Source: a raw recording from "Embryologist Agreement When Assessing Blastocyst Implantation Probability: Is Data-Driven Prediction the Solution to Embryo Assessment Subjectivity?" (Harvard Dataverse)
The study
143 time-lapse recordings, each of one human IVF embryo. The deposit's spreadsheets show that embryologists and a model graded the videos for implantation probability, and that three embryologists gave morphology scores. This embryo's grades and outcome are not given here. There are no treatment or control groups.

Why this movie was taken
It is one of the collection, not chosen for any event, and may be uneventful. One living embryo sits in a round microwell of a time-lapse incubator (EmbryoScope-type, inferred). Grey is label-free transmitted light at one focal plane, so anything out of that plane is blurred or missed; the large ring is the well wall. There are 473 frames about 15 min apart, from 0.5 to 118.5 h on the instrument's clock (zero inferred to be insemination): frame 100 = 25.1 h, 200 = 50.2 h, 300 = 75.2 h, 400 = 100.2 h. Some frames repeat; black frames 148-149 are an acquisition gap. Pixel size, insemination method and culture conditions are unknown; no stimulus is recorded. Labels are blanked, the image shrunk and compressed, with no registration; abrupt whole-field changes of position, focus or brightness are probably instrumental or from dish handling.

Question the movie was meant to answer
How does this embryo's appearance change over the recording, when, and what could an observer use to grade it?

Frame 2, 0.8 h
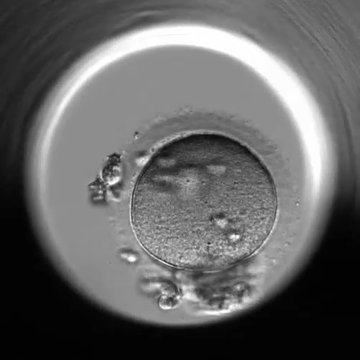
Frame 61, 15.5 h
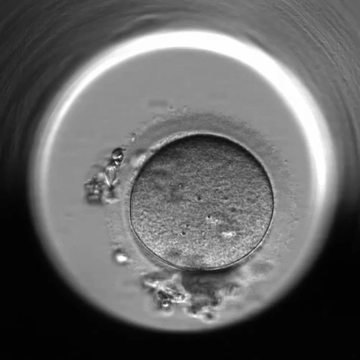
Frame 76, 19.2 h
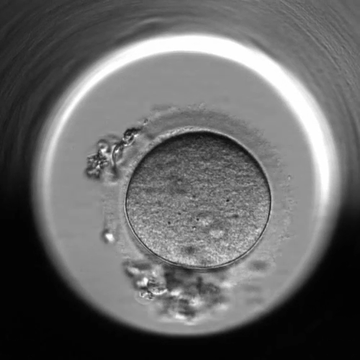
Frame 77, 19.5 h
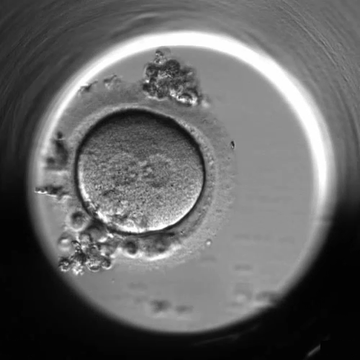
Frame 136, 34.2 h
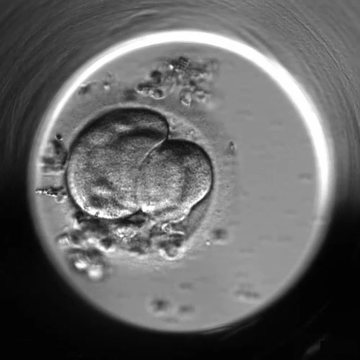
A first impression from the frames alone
Possible break in specimen or dish continuity between 19.2 and 19.5 h. Seen: within one interval the egg moves across the well and its attached clumps have a new arrangement. The paired pale patches vanish, the cell becomes about an eighth narrower, and two probable pronuclei appear where none was seen for 19 h. A small bright mark outside the well, at the lower edge of the field, and dark smudges in the well also appear and persist, whereas the earlier sheets lack the mark. Inference: the dish or well was changed or the egg transferred at a fertilization check; a different egg cannot be excluded from the images. Re-orientation of the same egg remains the simpler reading. This matters because the 'hidden pronuclei' conclusion and the early-cleavage comparison assume one continuous egg.

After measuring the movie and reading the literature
One embryo movie may show two different eggs
In one IVF recording the scene changes completely in a single step at about 19.5 hours, almost certainly because the dish was handled, and the smaller egg seen afterwards may well be a different one, although the images cannot prove it.

The images cannot settle whether one egg or two are shown here, because labels, laboratory records and other focal planes are unavailable. What is certain is that this one movie breaks between 19.2 and 19.5 h.

For the first 19 hours a large egg almost fills its zona. Its fitted diameter is 140.6-143.1 pixels in 38 of 38 frames. Two pale patches and some specks keep their places, and no frame from 2 to 76 shows two clear pronuclei. The three other recordings show pronuclei before 19 h and a visible gap around the egg from the start.

Then everything changes together. The frame difference is the largest outside the black gap. The egg and its cell clumps are rearranged, and a bright mark outside the well rises from at most 5 to 60 grey levels. The egg measures 128.1-130.6 pixels in 13 of 13 frames, a wide granular gap lies inside the zona, and two probable pronuclei appear, then fade by the next source frame. That frame is duplicated, which suggests wider source spacing. Handling at a fertilisation check is the likely cause, though no record says so.

The first reader thought re-orientation the simpler reading. Rolling alone should not shorten the longest axis from about 146 to at most 133 pixels, so I find it unlikely. Zona patterns before and after match at 0.34-0.44 in 35 comparisons, against 0.44-0.96 within single eggs and 0.21-0.59 between known different eggs. This favours different eggs, but the reference ranges overlap, and rolling out of the plane would also lower the score.

Two results speak against my reading. The apparent volume loss, 22-28%, is close to the 20.5 +/- 4.3% that implanting human eggs lose by pronuclear fading (PMC10538025); only its suddenness is unusual. And a pale blurred body at upper left, visible until about 15 h, could be an unfocused nucleus or polar body. Zona size does not help, since all the eggs are alike, and neither do the wall marks, which match across recordings.

I therefore put a different egg at about 65%, the same egg rolled and suddenly shrunk at about 25%, and re-orientation alone or an export splice at about 5% each. Early pronuclear fading is itself compatible with good blastocysts (PMC8458381).

There is no new biology. The practical point is limited to this recording: timing and appearance before 19.5 h, including any claim of hidden pronuclei, should not be attributed to the later blastocyst without the original label. None of the three other movies shows such a break. The source paper could not be read.

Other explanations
Same egg, rolled and shrunk by handling or medium change (about 25%). For: ordinary size of loss, compatible zona, hidden out-of-plane pronuclei possible, easy if the egg was pipetted. Against: no shrinkage in 38 of 38 fits over 18 h, then all at once, with little recovery (128.1 to about 130 px) by frame 89.
Same egg only re-oriented or refocused, no volume change (about 5%), the first reader's preferred reading. For: a single focal plane could cut below the equator. Against: sharp rims before and after, and a shorter longest axis.
Export splice of two files (about 5%, the remainder). Resampling, compression or contrast cannot create the egg, clumps and gap seen at 77, but an export that joins two wells or dishes under one name could produce the whole observation. Against: the duplicate frame also fits an ordinary pause.
Same well or new dish: undecided. The mark and glow suggest a different dish or seating, but both weaken later while the embryo moves and grows, so embryo position may influence them.

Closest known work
Nearest, opened: PMC10538025 (passages). Ooplasm volume falls from ICSI to pronuclear fading by 20.5 +/- 4.3% in implanting and 15.1 +/- 5.2% in non-implanting human embryos. Same: size of loss and a larger gap. Differs: here it appears in one interval at a break. Left as new: no biology, only the discontinuity in this public file.
PMC8458381 (opened, passages): pronuclei fading before 20 h explain many missed fertilisations, and such embryos make good blastocysts. Same: early fading. Differs: no specimen break.
PMC8713988 (opened, passages): mouse zygote cross-section changes 7-9%, with a quick fall (mean 19 min) after pronuclear breakdown. Differs: smaller, mouse; here about 16-19% in area, with pronuclei still visible.
PMC13731786 (not opened, search opening only): review of 0PN and 1PN embryos.
No paper on an exchanged egg in a public embryo movie was found in these searches.

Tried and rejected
Well-wall texture as a fingerprint: other recordings match as well.
Cytoplasm texture matching: same-egg and different-egg scores overlap (0.15-0.70), uninformative.
First ellipse and circle fits: some early frames and many controls latched onto debris or the zona; replaced for the main movie by the bounded fit. Cell sizes in the other movies are not claimed.
First zona comparison looked cleaner than it is: with more pairs the ranges overlap.
Zona size as proof of identity: circles placed by eye, similar in all eggs.
Faint marks in the dark exterior: seen in KOHP and LIDI too.

